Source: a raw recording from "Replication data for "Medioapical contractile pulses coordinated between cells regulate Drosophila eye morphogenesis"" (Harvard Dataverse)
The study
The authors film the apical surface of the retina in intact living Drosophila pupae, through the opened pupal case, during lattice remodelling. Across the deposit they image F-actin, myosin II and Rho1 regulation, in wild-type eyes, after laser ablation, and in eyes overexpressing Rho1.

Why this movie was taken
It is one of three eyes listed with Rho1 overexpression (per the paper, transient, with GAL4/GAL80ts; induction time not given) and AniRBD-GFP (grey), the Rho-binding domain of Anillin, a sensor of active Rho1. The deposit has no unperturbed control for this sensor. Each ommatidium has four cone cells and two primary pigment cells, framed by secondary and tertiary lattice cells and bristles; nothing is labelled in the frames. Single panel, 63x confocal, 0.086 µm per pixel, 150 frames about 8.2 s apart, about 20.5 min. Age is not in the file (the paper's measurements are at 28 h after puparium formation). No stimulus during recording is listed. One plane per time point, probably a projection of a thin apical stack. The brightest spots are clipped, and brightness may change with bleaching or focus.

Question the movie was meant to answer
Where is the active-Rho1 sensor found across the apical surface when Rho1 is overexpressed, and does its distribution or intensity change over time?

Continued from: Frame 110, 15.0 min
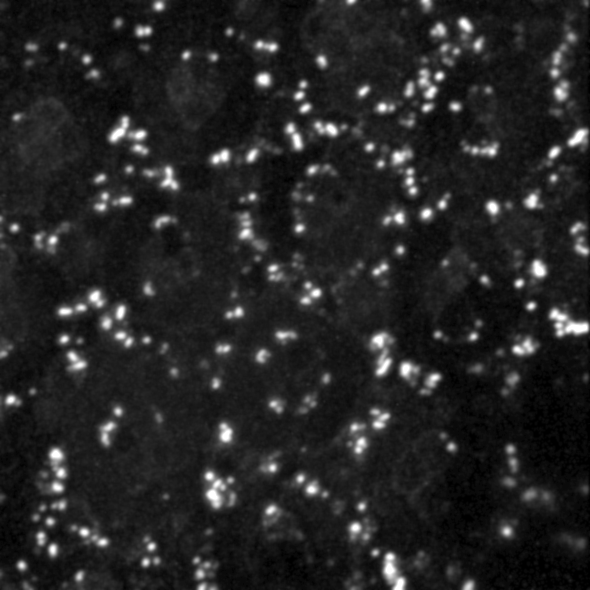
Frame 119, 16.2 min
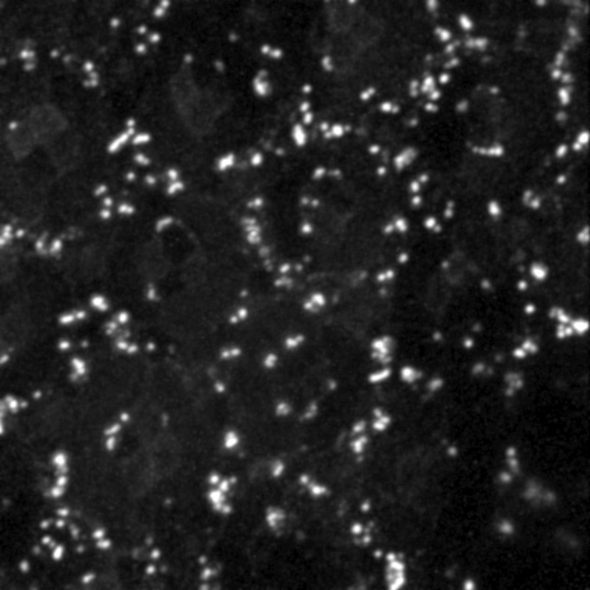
In the ommatidium left of centre, a cone cell re-expands. A dark, sensor-poor interior opens beneath the short bright arc that marks where the earlier contour broke up, widens from about 2.8 µm at 15.5 min to 3.0–3.3 µm by 16.1 min, and a thin rim extends down its far side. The rim stays dim while the interior grows, so widening goes with little cortical sensor, as expected if a cell relaxes after Rho1 activity has fallen. The interior could instead be rising into the section, but the arc at its edge stays where it was.

Diffuse cone patches right of centre and contours at lower right fade meanwhile, and average signal falls by about 10%, so focus or bleaching explains those losses better than Rho1 switching. The central group's two edge puncta drift with the surrounding arc and stay about 5.1 µm apart.

The lattice bodies keep repacking. The rosette below the central cone cells packs together again, a body in the lattice to its lower right swings from upright to nearly flat by 15.8 min, and a lower-left clump loosens into small granules. Reversal of the rosette again favours tethered vesicles or aggregates.

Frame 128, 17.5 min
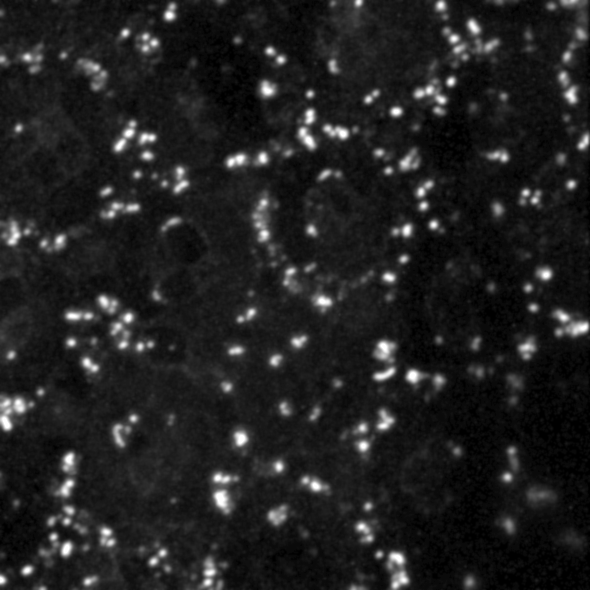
The cone cell left of centre keeps expanding and its neighbour opens below it. The first widens from about 3.2 to 3.7 µm while keeping its bright upper arc and a thin far rim that grows no brighter; the second sensor-poor interior is clear by about 17.1 min. Two adjoining rounded cells widening together with dim rims fit relaxed cone cells with little active Rho1 at their edges, although an upward shift of this patch into the section could add to the effect. Diffuse cone patches at upper left fade from about 16.8 min as a faint contour appears at lower right, which changing depth explains well enough. The central group's edge puncta drift with the tissue and stay about 5.1 µm apart, so its shortened left side has not relaxed.

The sensor-rich bodies keep repacking. In the lower-left ommatidium, two aligned bodies gradually join into a curved bar beside a third, while the lattice cluster to its right parts by 17.1 min into a short row and a compact body. Four loose bodies at upper left gather into a tight rosette. Joining and parting at the same time in nearby clusters suggests local movement of tethered vesicles or aggregates, not coordinated Rho1 activation.

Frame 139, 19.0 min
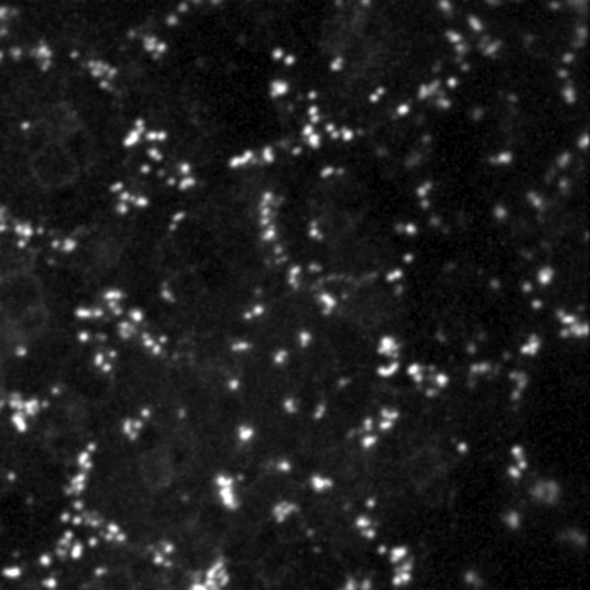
The active-Rho1 sensor still shows no tissue-wide pulse, and the outlined profile left of centre is lost: its bright upper arc and thin far rim persist to about 18.4 min, then fade until mainly two small puncta remain. Meanwhile, rounded cone contours emerge at upper left and near the left edge, while lattice bodies right of the central arc dim. Loss and gain in separate ommatidia again fit shifting depth better than Rho1 switching. Beneath the central cone group, dim beads become a thin, wavy line by 18.7–19.0 min, probably a cell contact sampled more fully, though modest cortical Rho1 activity is possible.

The left lattice drifts toward the central ommatidium, slightly narrowing the unit between. The central edge puncta keep nearly the same spacing, so whole-eye movement or local deformation is likelier than constriction there.

The curved bar in the lower-left ommatidium breaks back into separate bodies by 18.7 min, and a nearby lattice cluster packs into an upright bar. Such reversals still favour tethered vesicles or aggregates.

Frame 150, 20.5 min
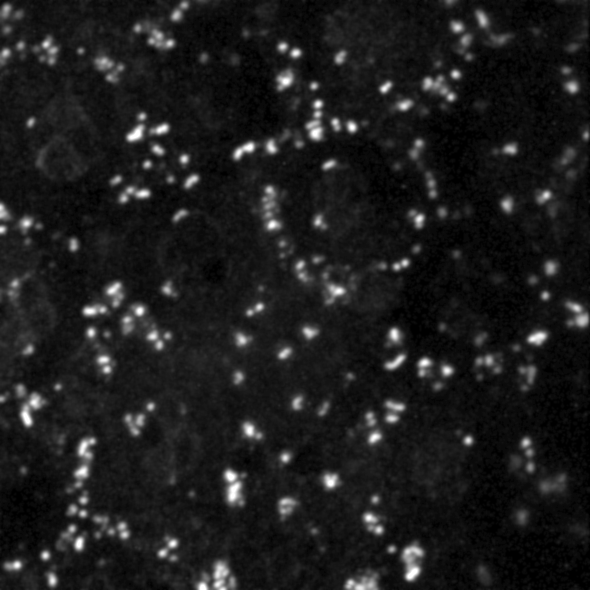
The active-Rho1 sensor ends the recording in the same places as it began, in discrete bodies around ommatidia and in the lattice, but at about half its starting brightness and with far fewer clipped spots. The loss is gradual and field-wide, so bleaching or focus could explain it and it cannot be read as falling Rho1 activity. At upper left, the cone contour that appeared in the last note narrows from about 3.3 to 2.7 µm after 19.5 min and brightens along one side although the field dims, which fits another cone cell beginning to contract with local Rho1 activity; the rim is faint, so I hold this loosely.

Beneath the central cone group, the wavy line gives way to a small ring beside a bright body by about 19.8–20.2 min, then breaks into beads. That makes a stable cell contact less certain; a sensor-bearing vesicle or clustered small bodies could also be involved. Bodies complete the right side of the central arc from about 19.9 min, probably through changing depth. The central edge puncta stay about 5.2 µm apart.

Lower-right lattice clusters still repack: a short row opens into a loose group, and a curved body straightens. Vesicles or aggregates remain likeliest there, but without a control or organelle marker, neither their identity nor the effect of Rho1 overexpression can be settled.

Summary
The pupal retina is an epithelium in which cone, primary and lattice cells remodel their apical contacts. In other Drosophila epithelia, pulses of active Rho1 drive actomyosin contraction (PMC7043108). Here, under Rho1 overexpression, AniRBD-GFP sat mainly in bright bodies around the ommatidia and in the lattice from 0.0 to 20.5 min, with weak signal on primary cells and cone-cell contours. These bodies joined, turned and parted within small territories, as tethered vesicles or aggregates would; the depositors report that this sensor aggregates, mainly in lattice cells, when Rho1 is overexpressed.

Individual cone cells behaved differently. Their smooth contours gained sensor, became granular, closed in and broke into puncta, each on its own schedule. In the central group, one ring held 3.3–3.4 µm until about 11.7 min, then shrank to 1.9 µm by 13.4 min as its rim brightened about twofold. Its flanking puncta drew in from 5.9 to 5.0 µm and stayed close, while the surrounding arc did not close in. A cell left of centre went from 4.0 to 2.4 µm between 6.6 and 8.3 min, and its dark interior reopened from 15.5 to 17.5 min. These look like contractions of single cone cells with local Rho1 activity, though myosin was not imaged.

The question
Mostly answered for location, partly for change. The sensor is mostly in discrete bodies around ommatidia and in the lattice, with weaker, changing rims on cone cells (0.0, 9.5, 13.8, 20.5 min). Distribution changes in two ways: lattice bodies repack, and cone-cell rims brighten and collapse cell by cell. There was no biological pulse across the tissue. Mean signal fell by nearly 40% to 3.7 min, jumped about 1.6-fold in one frame at 3.9 min, probably from refocusing or an interruption, and then fell by about half to the end. Bleaching and focus could explain these field-wide changes, and clipping hides the brightest signal. The movie cannot show whether the lattice bodies contain active Rho1 or trapped sensor, nor, without an unperturbed control, whether overexpression caused any of this.

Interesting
1. Cone cells seem to contract one at a time with sensor on their contours (0–3, 4–5, 6–8.5, 11–14 min). The same sequence occurs in both other overexpression eyes; one cell there shrank from about 4.0 to 2.6 µm as its rim doubled and its field stayed equally bright. I am confident of the sequence and fairly confident that it is contraction, because touching neighbours can change oppositely; a tapered cell moving through the section is the main alternative. Fast z-stacks with a membrane marker and myosin II, plus Rho kinase inhibition, would test it.

2. The collapsing contours leave puncta. These may be condensed cortical foci, internalised membrane or aggregates, and could be one source of the persistent bodies. This is a guess. A Rho-binding-dead sensor and Rab5, Rab7 or Lamp markers would separate these.

3. Two puncta flank the left central cone cell throughout, and their spacing shortened by about 15% between 11.7 and 13.8 min without recovering. They may mark contacts where cone and primary cells meet. Their persistence is clear; the site is a guess. Co-imaging E-cadherin would test it.

